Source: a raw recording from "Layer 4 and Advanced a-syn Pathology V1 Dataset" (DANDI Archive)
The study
Alpha-synuclein preformed fibrils, which seed Lewy-like aggregates, were injected into mouse primary visual cortex (V1). Neuronal calcium was then imaged there in vivo, in layer 4 at 3-6 months after injection and in another mouse line at a later stage. The file does not say whether this mouse received fibrils or was a control.

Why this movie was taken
It is one of many runs collected to follow V1 activity; this one is a spontaneous activity run at 6 months, with no stimulus described. Live Scnn1a-Cre:GCaMP8s mouse, two-photon imaging. GCaMP8s, mainly in layer 4 excitatory neurons, brightens when they fire; it does not label aggregates. Left: fluorescence, fixed contrast, gamma 0.8. Right: same field, dF/F above each pixel's 30th percentile in this clip, 0% (black) to +87% (white), extra smoothing, dim pixels damped; fine speckle is noise and embossed edges are tissue motion. Raw frames 117-716 of 3000 at 10 Hz, 4 averaged per frame (0.4 s apart), clip time 0-59.6 s. Averaging hides faster events. Frames were rigidly aligned (largest shift 2 px); bleaching was not corrected. Scale not recorded; the view may be rotated or mirrored. The clip was not chosen for its content and may be uneventful.

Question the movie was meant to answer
Which cells in this field change in calcium signal without a described stimulus, when, how often, and are any changes shared between cells?

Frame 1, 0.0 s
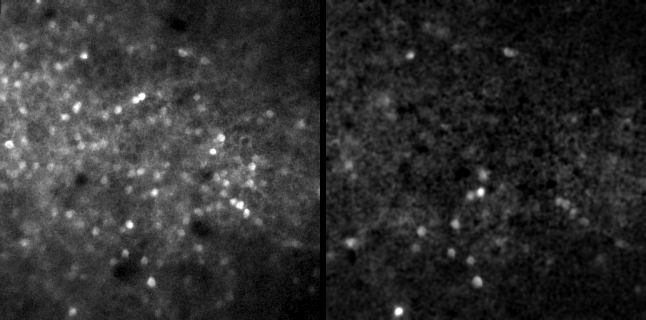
The cells here are mainly layer 4 excitatory neurons of mouse primary visual cortex, packed as small round somata within a haze that is probably their out-of-focus neurites and neighbours. The dark gaps between them are probably blood vessels. In V1, layer 4 receives visual input from the thalamus, amplifies it through local excitatory connections under tight inhibition, and passes it to other layers. Without a described stimulus, remaining thalamic drive, recurrent input and arousal can still make these cells fire; calcium then enters through voltage-gated channels and GCaMP8s brightens. The study asks whether seeded alpha-synuclein pathology alters this activity, but this mouse's treatment is unknown and aggregates are not labelled.

At the start, activity is sparse and uneven. Roughly a dozen or more somata stand above their own baseline, most strongly one isolated cell near the field's edge and one of a close pair nearer the centre, and most raised cells lie in the same half of the field. Several of the brightest somata in raw fluorescence show little dF/F, so their brightness probably reflects reporter level or steady calcium rather than a current transient. The raised cells may share an event, but one frame cannot show whether they rose together or are decaying from separate bursts.

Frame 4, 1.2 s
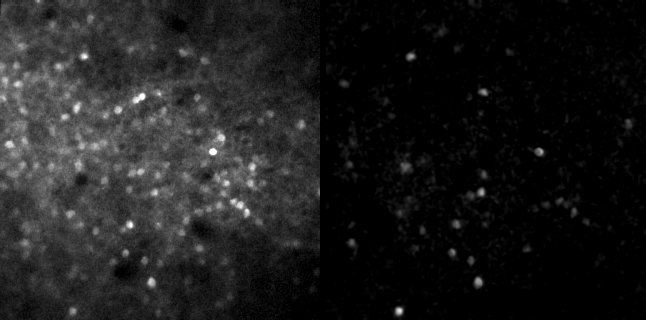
Firing appears to be passing between a few layer 4 cells rather than recruiting the population together. One soma in the upper-middle part of the field brightens to a peak at 0.8 s and is already dimmer at 1.2 s, while a second, to one side, begins rising at 0.8 s and is brighter still at 1.2 s. A cell near the lower edge and another just above it build to a peak at 0.8 s, whereas a cell near the top edge fades. These staggered changes suggest separate short bursts, probably driven by differing synaptic inputs.

The isolated edge cell and the brighter cell of the central pair stay raised but weaken. In other work, single-spike GCaMP8s signals fall within a few hundred milliseconds, so these cells have probably kept spiking or are clearing a larger calcium load.

Between 0.8 and 1.2 s, the haze drops by about a tenth across the whole field while the somata keep their outlines, so a focus shift is unlikely. Neurites may have quieted together, although a small change in brightness could contribute.

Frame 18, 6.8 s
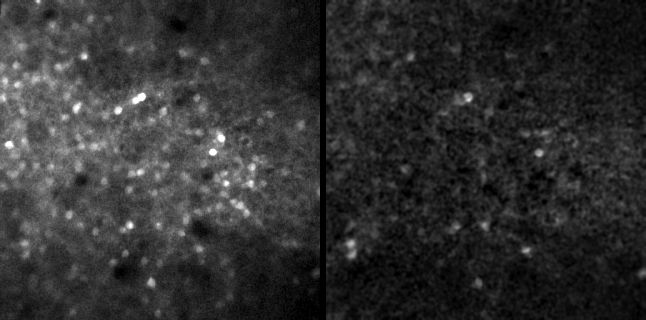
The early bursts are ending and activity is passing to other layer 4 cells, while a diffuse rise develops across the tissue. The isolated edge cell falls to near baseline by about 4.8 s and the brighter cell of the central pair fades over similar seconds. Such slow losses fit firing that tapers off better than a single spike's decay. A few cells stay raised for most of the interval, probably through repeated firing, and two of them weaken by 6.8 s. Near one edge, a soma strengthens by 3.2-4.0 s and an adjacent one is clearly raised by 6.8 s.

From 4.8 s the haze climbs, and at 6.8 s a close row of somata in the upper-middle field brightens with it. Rising thalamic or recurrent input, perhaps with arousal, could excite neurites and cells together. However, ring-like outlines and streaks appear over the same seconds, so tissue motion or a focus change may contribute. Most somata do not brighten strongly, which argues against population-wide firing.

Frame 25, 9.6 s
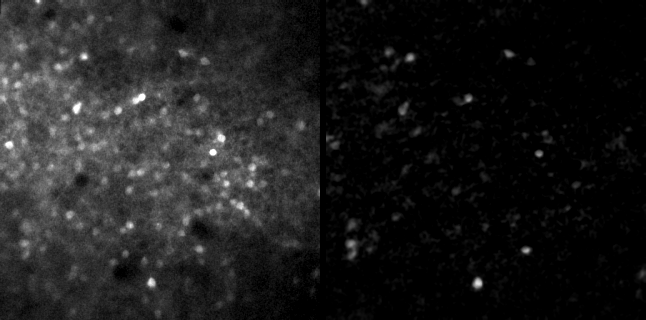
The diffuse activity peaks and subsides while a scattered set of layer 4 cells takes its own course, so their somatic firing is not simply the haze in miniature. The haze is strongest at 7.2 s, especially around the upper-left cells, and is nearly gone by 9.6 s. That patchiness fits a passing wave of neurite input, perhaps thalamic or arousal-related, and the somata show no blurring that would point to a focus change.

As the haze falls, the lower-edge cell that peaked at 0.8 s and had sunk to a weak signal climbs again from 7.6 s to the brightest in dF/F by 8.8 s and stays high, probably through repeated spikes whose calcium adds up. Two other cells, one of them the soma that began firing at 0.8-1.2 s, peak around 8.0 s and then fade. Two upper-left neighbours are both raised by 8.0 s and may share input. A cell below them rises from about 7.6 s, while another pair near the top becomes clear only by 8.8 s. A common input may have raised excitability, but these staggered onsets argue against synchronous recruitment.

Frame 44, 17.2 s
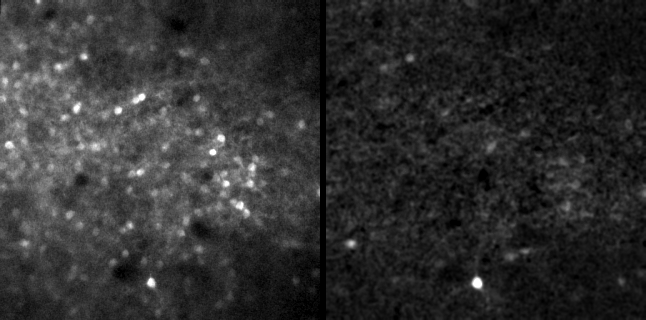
Activity narrows to a few persistent layer 4 cells as most of the earlier somatic transients end. The soma near the lower edge stays raised throughout and is strongest at 17.2 s, so it has very probably kept spiking, with a fresh burst at the end; decay from one burst would not last this long or climb again. Its weaker signal at 13.6 s coincides with a field-wide drop, so it need not mean a pause in firing. One upper-left cell and one near the lower-left edge also persist, though the upper-left one is fading by 17.2 s.

Other cells fire more briefly. A soma in the right-hand cluster builds to a peak at 12.0 s and is nearly gone by 13.6 s, while three upper-left neighbours are raised together at 12.0 s, possibly through shared input.

From 16.0 s the haze returns, strongest around the right-hand cluster by 17.2 s. Local neurite input may be rising there, but the field-wide component and streaks leave motion or focus possible.

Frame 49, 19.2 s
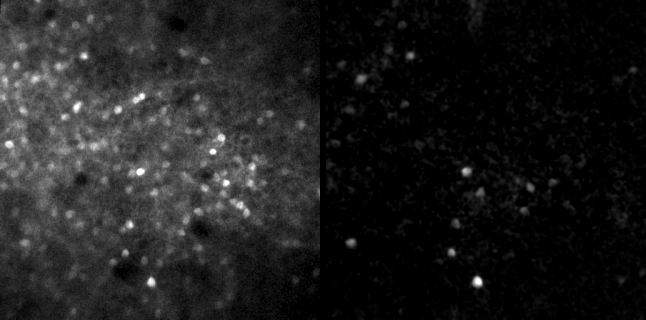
A loose group of layer 4 cells now becomes active within about a second, the clearest sign so far of partly shared drive. Two upper-left somata join a neighbour that was already raised at 17.2 s: both are clear by 18.0 s and stronger at 18.4 s. One then fades while the other lasts to 19.2 s. A central soma is faint at 18.0 s and climbs to 19.2 s. By 18.8 s a cell beside it, others near the right-hand cluster and two below have risen too. About ten cells start within just over a second, somewhat more than independent firing would usually align, and they are spread from the upper left toward the lower edge. Common thalamic or arousal-related input, spread by recurrent excitation, could produce such a cascade, but the onsets are staggered and most somata stay quiet.

The lower-edge cell stays very bright, probably through continued spiking.

The local haze around the right-hand cluster breaks up after 17.6 s, and haze everywhere drops by about a tenth at 19.2 s while the active somata remain. The somata neither blur nor move, so neurites quieting together fits better than a focus shift. In other V1 work, layer 2/3 neuropil fluctuates coherently over at least 200 micrometres [PMC5519560]. A brightness change is not excluded.

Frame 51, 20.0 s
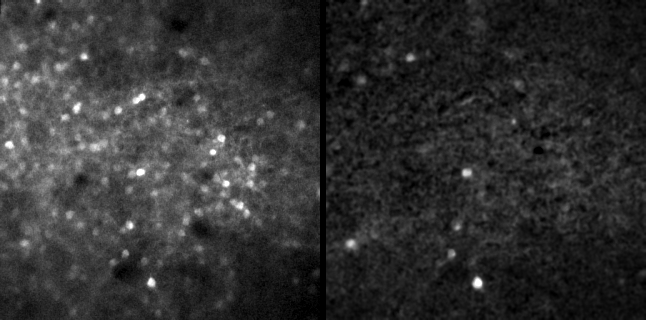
The loosely shared activation is breaking up, leaving a few layer 4 cells that keep their own sustained activity. The central soma, the lower-edge cell and the lower-left cell stay bright to 20.0 s despite the changing background, so they have probably continued spiking. The cell beside the central soma and those in the right-hand cluster weaken at 19.6 s and are barely distinct by 20.0 s, which would fit brief firing after a short common input. Two upper-left cells also fade. A soma to the upper left of the central one appears at 19.6 s but is lost by 20.0 s, too brief to count securely as a burst.

The haze rebounds within 0.8 s. The field slips slightly at 20.0 s, which explains the embossed streaks, but the somata keep their outlines, so little points to a focus shift. The soma just above the right-hand cluster, active over the first 12 s, now stands dark against the haze, as a bright but silent cell would when neurites around it brighten. A rebound this fast is within reach of neurites carrying GCaMP8s, which follows activity quickly [PMC10060165], so neurites may have quieted briefly at 19.2 s and resumed.

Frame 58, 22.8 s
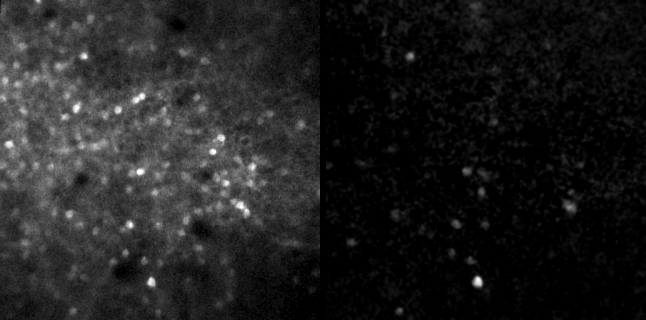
Layer 4 activity is changing hands again: the cells that outlasted the shared activation wind down while others take brief turns. The lower-left cell fades steadily from 20.4 s and is faint by 22.8 s, and the central soma loses signal more gradually. Both declines take seconds, which suggests firing that tapers rather than stopping at once. The soma between the central and lower-edge cells brightens by 20.4 s, holds to 21.6 s and then weakens, a probable short burst.

In the right-hand cluster, a soma that is faint at 21.6 s is clear by 22.0 s and still raised at 22.8 s, even as the haze drops. A cell just below the central soma emerges at 22.4-22.8 s. These staggered onsets look more like separate local inputs than another common drive.

The lower-edge cell stays brightest, so it probably keeps spiking. The haze falls, returns with streaks at 22.0 s and falls again. A slight slip of the field at 22.0 s accounts for the streaks, but the somata are not blurred, so the swings of haze fit waxing and waning neurite input better than focus shifts.

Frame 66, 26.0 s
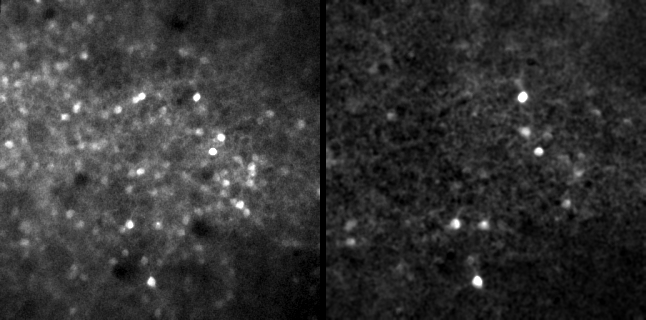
A new set of layer 4 cells takes over, and the staggered spread among nearby cells fits locally shared drive better than the isolated turns just before. Above the right-hand cluster, the soma that fired over the first 12 s returns at 24.4 s after about 12 s of quiet, and a neighbour follows by 24.8 s. A third, farther up, goes from almost nothing at 24.8 s to the brightest in dF/F by 25.6 s, which suggests an intense burst of spikes. The faint extension above it could be its dendrite or another cell.

Farther down, the soma between the central and lower-edge cells fades, then rebrightens by 25.6 s alongside a companion that emerged at 24.4 s. The lower-edge cell weakens to about half by 25.2 s and recovers by 26.0 s, so its spiking probably slowed and picked up again. Common thalamic or recurrent input could link these groups. The haze also rises, but these bright somata far exceed it. Meanwhile, the central soma is lost. In the right-hand cluster, one cell fades after about 23.2 s, while the one touching it dims by 24.8 s and is clear again at 26.0 s.

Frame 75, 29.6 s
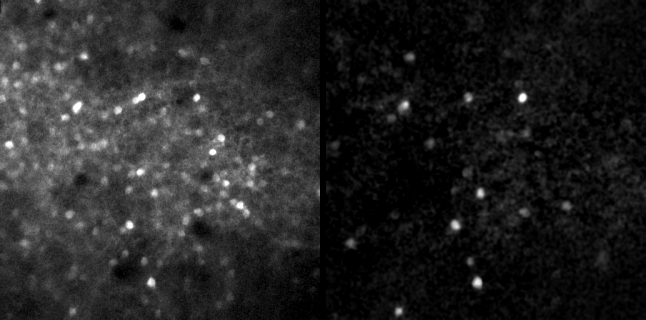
Layer 4 activity shifts from the group above the right-hand cluster to a new set of upper-left cells. The two lower members of the former group fade from 26.4 s and are almost lost by 28.8 s. The topmost stays intense to 29.6 s, so it has probably kept spiking after its neighbours stopped. Any common drive to the three was therefore probably brief.

In the upper left, haze rises locally at 28.4 s as one soma brightens. A neighbour and two cells farther toward the centre are visible by 28.8 s, and another above is clear at 29.6 s. Local neurite input may be recruiting them in sequence. By 29.6 s the haze falls by about a tenth across the field without blurring or moving the somata, so neurites may have quieted together. Several of these somata stand out against it, so their rise is not simply background.

The brighter cell of the early central pair builds slowly from 27.2 to 28.8 s, probably through accumulating spikes, and the isolated edge cell that was active at the start is raised again from about 27-28 s. The lower-edge cell stays active, while the companion between it and the centre fades after 27.2 s.

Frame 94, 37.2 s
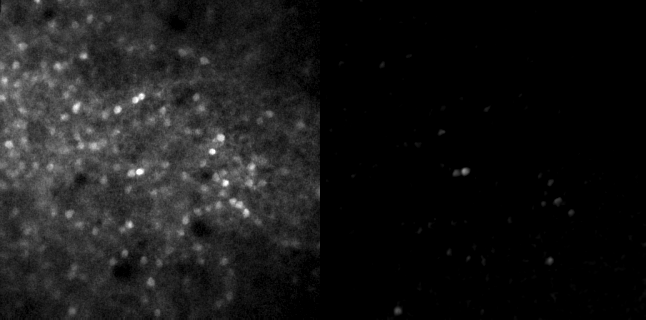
Layer 4 activity passes from long-active cells to a close central pair. The topmost cell of the group above the right-hand cluster fades first, with the brighter cell of the early central pair and the soma between the centre and the lower-edge cell fading close behind. The lower-edge cell, strong at 30.8 s, declines through 33.6 s. When haze returns at 34.8 s it is weak and the other three are not distinct, so their spiking probably did taper.

Scattered upper cells rise to a modest peak near 32.8 s, together with one of the lower cells of the former group. By 34.8 s one member of a second central pair dominates, which suggests a burst of spikes, and a soma toward the lower edge brightens with it. The first weakens by 36.0 s, while its partner, the central soma that fired from 18 to 23 s, becomes the brighter of the two. Shared or recurrent input could link them, though partial signal overlap between touching somata is possible.

The isolated edge cell stays raised, strongest near 33.2 s. From 35.6 s dF/F drops across the field. Haze and quiet somata lose a similar share, about 18% and 14%, and the field slips slightly sideways, so movement or a brightness dip may add to any real quieting. Right-hand cluster cells that are faintly visible by 37.2 s may be starting to fire.

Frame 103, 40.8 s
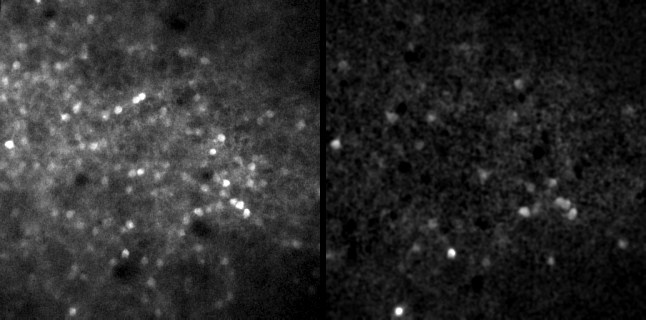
Layer 4 activity passes from the central pair to the right-hand cluster, where neighbouring cells become active together. The pair fades from 37.6 s and is no longer distinct by 40.8 s, so its firing has probably tapered off. In the cluster, a row of adjoining somata is faint at 39.2 s, clear by 39.6 s and stays raised to 40.8 s, which supports the earlier suspicion that these cells were starting to fire. Shared thalamic or recurrent input could hold them active together, though touching somata may exchange some signal. A cell just beside the row joins only by 40.8 s.

Elsewhere, cells keep their own timing. A soma at the opposite edge jumps between 37.6 and 38.4 s, probably in a strong burst, then weakens slowly. The bottom-margin cell re-intensifies by 39.6 s, and one next to a probable vessel goes from faint at 40.0 s to very bright at 40.8 s.

Haze returns from 39.2 s as the field slips back into place, so movement may contribute. The somata that stand out dark against it are probably bright cells that stayed silent while neurites around them brightened.

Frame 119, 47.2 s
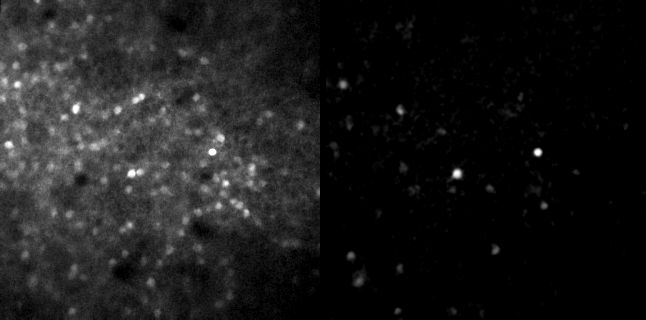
The right-hand cluster's shared activity breaks up, and layer 4 firing scatters across the field before concentrating in two cells. The row's somata fade at different rates, the outermost lasting past 44.0 s, while another cluster soma strengthens from about 43 s and persists past 46.0 s. Any common drive to the row was therefore probably brief. The cell beside the probable vessel is nearly lost by 42.8 s, so its burst was short.

Between 44.0 and 45.2 s, several widely separated cells rise, among them lower-left neighbours, a cell near the field's edge and the topmost cell of the group active around 26 s. Their spread would suit a broad input, but this many onsets could coincide by chance. The soma just above the cluster, which had fired over the first 12 s and again at 24-29 s, joins from 44.4 s and is intense by 45.6-47.2 s, probably as repeated spikes load it with calcium. One member of the recent central pair is raised by 43.2 s, dips at 46.0 s, then flares by 46.8-47.2 s, which suggests a second burst. Their differing courses argue against one driver.

The bottom-margin cell tapers only after 44.0 s. The field-wide haze swings up and down, then falls by 47.2 s. The somata keep their outlines, so a focus shift is unlikely, but neurite quieting and a brightness dip both remain possible.

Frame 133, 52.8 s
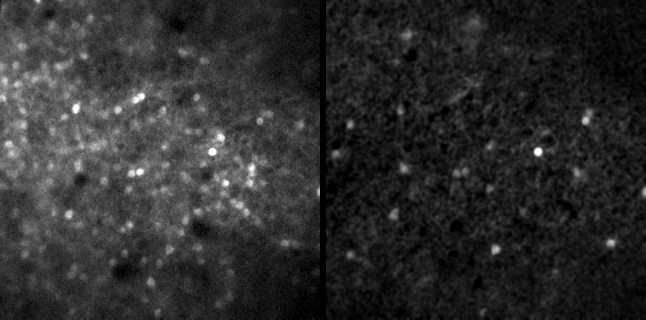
Layer 4 activity stays anchored in one persistently firing cell while its neighbours take shorter turns. The soma just above the right-hand cluster remains intense through 52.8 s. It has been raised since about 44 s, far longer than one burst's decay would allow, so it has very probably kept spiking. The central soma that flared at 47.2 s holds to 49.2 s, then fades over a few seconds as firing tapers and calcium clears.

A soma toward the lower edge, below the cluster, flares at 48.0 s and has already weakened by 49.2 s, which fits a brief burst. Farther up from the cluster, one of two touching somata is faint at 48.0 s and clear by 49.2 s. Its neighbour is more distinct by 50.0 s, and both last, possibly through shared input, though their signals may overlap.

By 52.8 s the lower soma rebrightens and others stand out near the right margin and at lower left. They exceed the returning haze and may share a new drive. Somata that look dark against that haze are probably bright cells that stayed silent while the neurites around them brightened.

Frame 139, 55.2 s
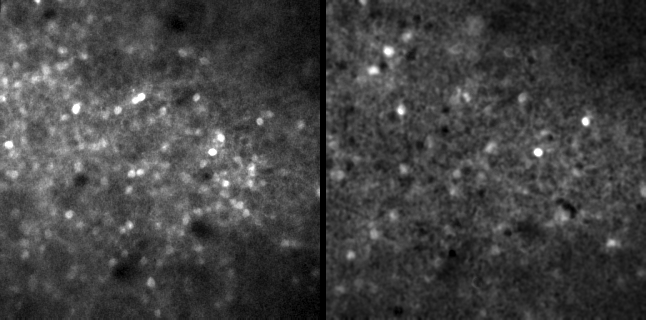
Layer 4 activity moves to three upper-left somata, which join in sequence within about a second. The one nearest the centre strengthens from 53.2 s and is intense by 53.6 s. Two close neighbours farther toward the top are barely distinct then, clear by 54.0 s and still brighter by 54.8-55.2 s, while the first stays high. Sustained, climbing signals suggest repeated spikes adding calcium. The order could reflect shared thalamic input reaching threshold at different times, or recurrent excitation, though 0.4 s frames cannot show one cell driving another.

The cells that stood out at 52.8 s separate: the soma toward the lower edge is almost lost by 53.6-54.0 s, whereas the one near the lower right margin dims only in part and is stronger again at 55.2 s. Any shared drive was therefore brief. One of the touching pair above the right-hand cluster strengthens from 54.4 s after its partner has faded, so they differ in firing. The soma just above the cluster probably keeps spiking. At 55.2 s haze rises by about a tenth across the field with little change in the somata's outlines, so neurite input probably grew while these cells fired.

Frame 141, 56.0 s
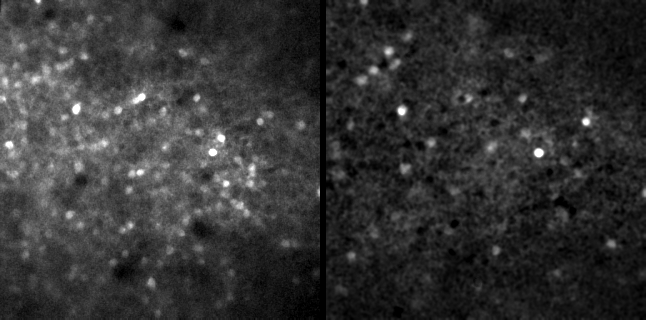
The upper-left layer 4 group is widening even as its first strong burst passes. The two close neighbours weaken by 56.0 s, while two more somata beside them, faint or indistinct at 55.2 s, emerge by 55.6 s and stand out at 56.0 s. The soma nearer the centre re-strengthens over the same interval, probably with fresh spikes, so the members no longer follow one time course. Local recurrent excitation or staggered thalamic input could spread activity this way, although signal overlap between such close cells could contribute.

The soma just above the right-hand cluster and its touching-pair neighbour farther up stay intense, so both have probably kept spiking. A soma close to the former appears only at 56.0 s, too recently to call a burst. About twenty cells across the field are raised together near 55.6 s, slightly more than independent firing would usually give, so some weak common drive is possible.

Haze falls steadily across the field, and the lower-left and lower-right cells fade with it. Falling neurite signal or brightness may therefore exaggerate their decline, but cannot explain the somata that rise.

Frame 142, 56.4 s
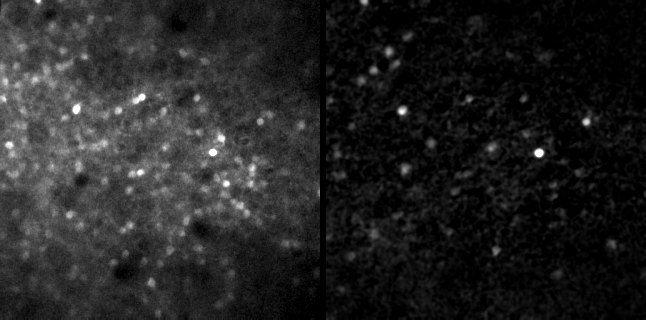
The same layer 4 cells stay active while the haze between them falls by about a tenth across the field within 0.4 s. Quiet somata dim slightly less, by about 8%, and keep their outlines, so a focus shift explains the fall poorly. Neurites briefly quieting together is a plausible cause, since GCaMP8s follows activity fast [PMC10060165] and V1 neuropil in other work fluctuates coherently over at least 200 micrometres [PMC5519560]. A small dip in brightness could still add to it. The steadily bright soma beside the intense one just above the right-hand cluster dims as other quiet somata do.

The intense soma stays at the top of the displayed range, so it has very probably kept spiking, but changes in its firing would be hidden. Its touching-pair neighbour farther up dims, as do the five upper-left somata, including the one nearer the centre. All still stand clear of the dark background, so their calcium remains raised, and the fall alone does not show that firing stopped. The soma that appeared at 56.0 s beside the intense cell is now faint, so it does not qualify as a burst.

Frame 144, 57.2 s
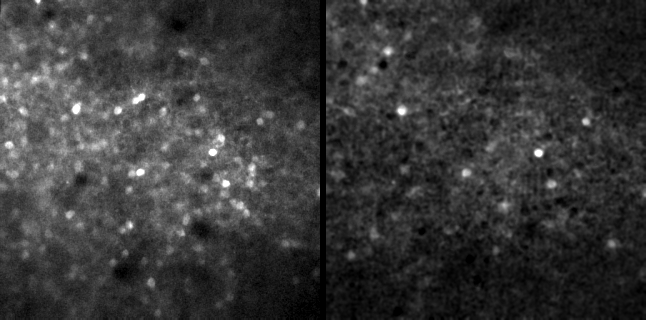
A layer 4 soma near the centre fires abruptly, a new onset independent of the upper-left group. It is the central soma that was active from 18 to 23 s and again around 36-40 s. It is indistinct at 56.4 s, among the brightest in dF/F at 56.8 s and slightly weaker at 57.2 s. So fast a rise suggests a short burst of spikes rather than slowly accumulating calcium. It brightens in raw fluorescence too, before most of the haze returns, so background does not explain it.

By 57.2 s a right-hand cluster soma and a weaker one below it have also risen. They could share thalamic or recurrent input with the central cell, but three staggered onsets are weak evidence of that.

The upper-left group narrows: one member is nearly lost, another dims and its brightest close neighbour recovers, while the soma nearer the centre stays intense. That soma and the one just above the cluster have probably kept spiking. The haze rebounds within 0.8 s while the somata keep their outlines, so a quick return of shared neurite activity is plausible and a focus shift has little support.

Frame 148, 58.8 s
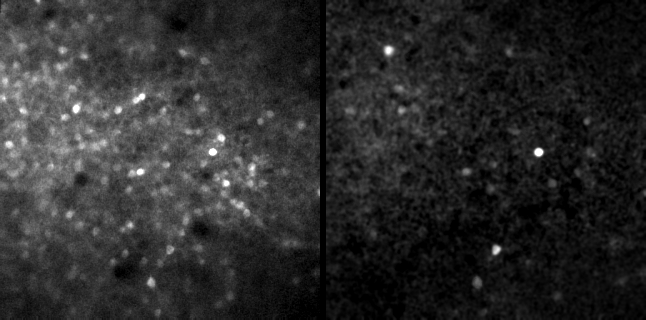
Layer 4 firing narrows to two strongly active cells as others fade, then restarts toward the lower edge. The soma just above the right-hand cluster stays intense, so it has very probably kept spiking. One upper-left soma climbs until 58.0 s and stays bright, while the group member nearer the centre fades steadily from 57.6 s and is faint by 58.8 s. These opposite courses suggest that any input the two shared no longer dominates.

The central soma that fired at 56.8 s declines over about two seconds but is still raised, which fits a short burst followed by tapering spikes and calcium clearance. The cluster soma and the weaker one below fade faster, so their possible shared drive was brief at most.

Toward the lower edge, the cell that was active for most of the first 35 s and then silent emerges at 58.0 s and is clear by 58.4 s. A neighbour, the soma that flared at 48.0 s, jumps from indistinct to very bright by 58.8 s, probably in a burst. Both brighten as the haze falls, so background does not explain them. They could share local input, but their staggered onsets leave that uncertain.

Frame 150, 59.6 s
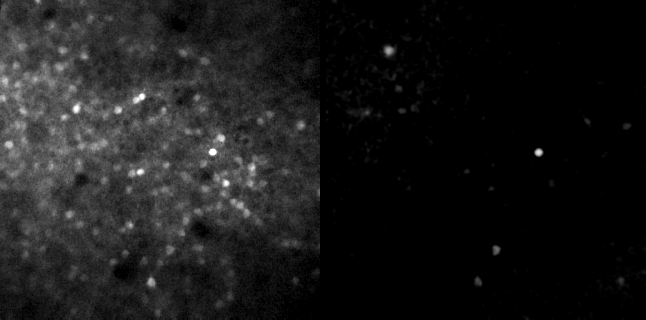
Layer 4 activity thins again at the end of the clip, with one soma still dominating. The soma just above the right-hand cluster remains brightest through the falling background, so it has very probably kept spiking. The lower-edge soma that jumped at 58.8 s is already weaker by 59.2 s, also in raw fluorescence, which suggests a brief burst, while its neighbour changes less. The upper-left soma and the central one dim as well, but partly with the haze.

Two somata, near the right margin and toward the lower right, become easier to see by 59.2-59.6 s only because their surroundings darken. They do not clearly brighten, so no new firing is shown there.

The haze is lost across most of the field first and lingers in the upper left, which a uniform dimming alone would not do. The somata keep their outlines, so a focus shift or tilt has little support. Neurites falling quiet region by region is plausible, although haze and quiet somata fall by nearly the same share, so a brightness dip may add. Over the minute, staggered bursts, a few long-active cells, several cells that return for second or third bouts and brief loose groupings prevail, without clear population-wide somatic synchrony.

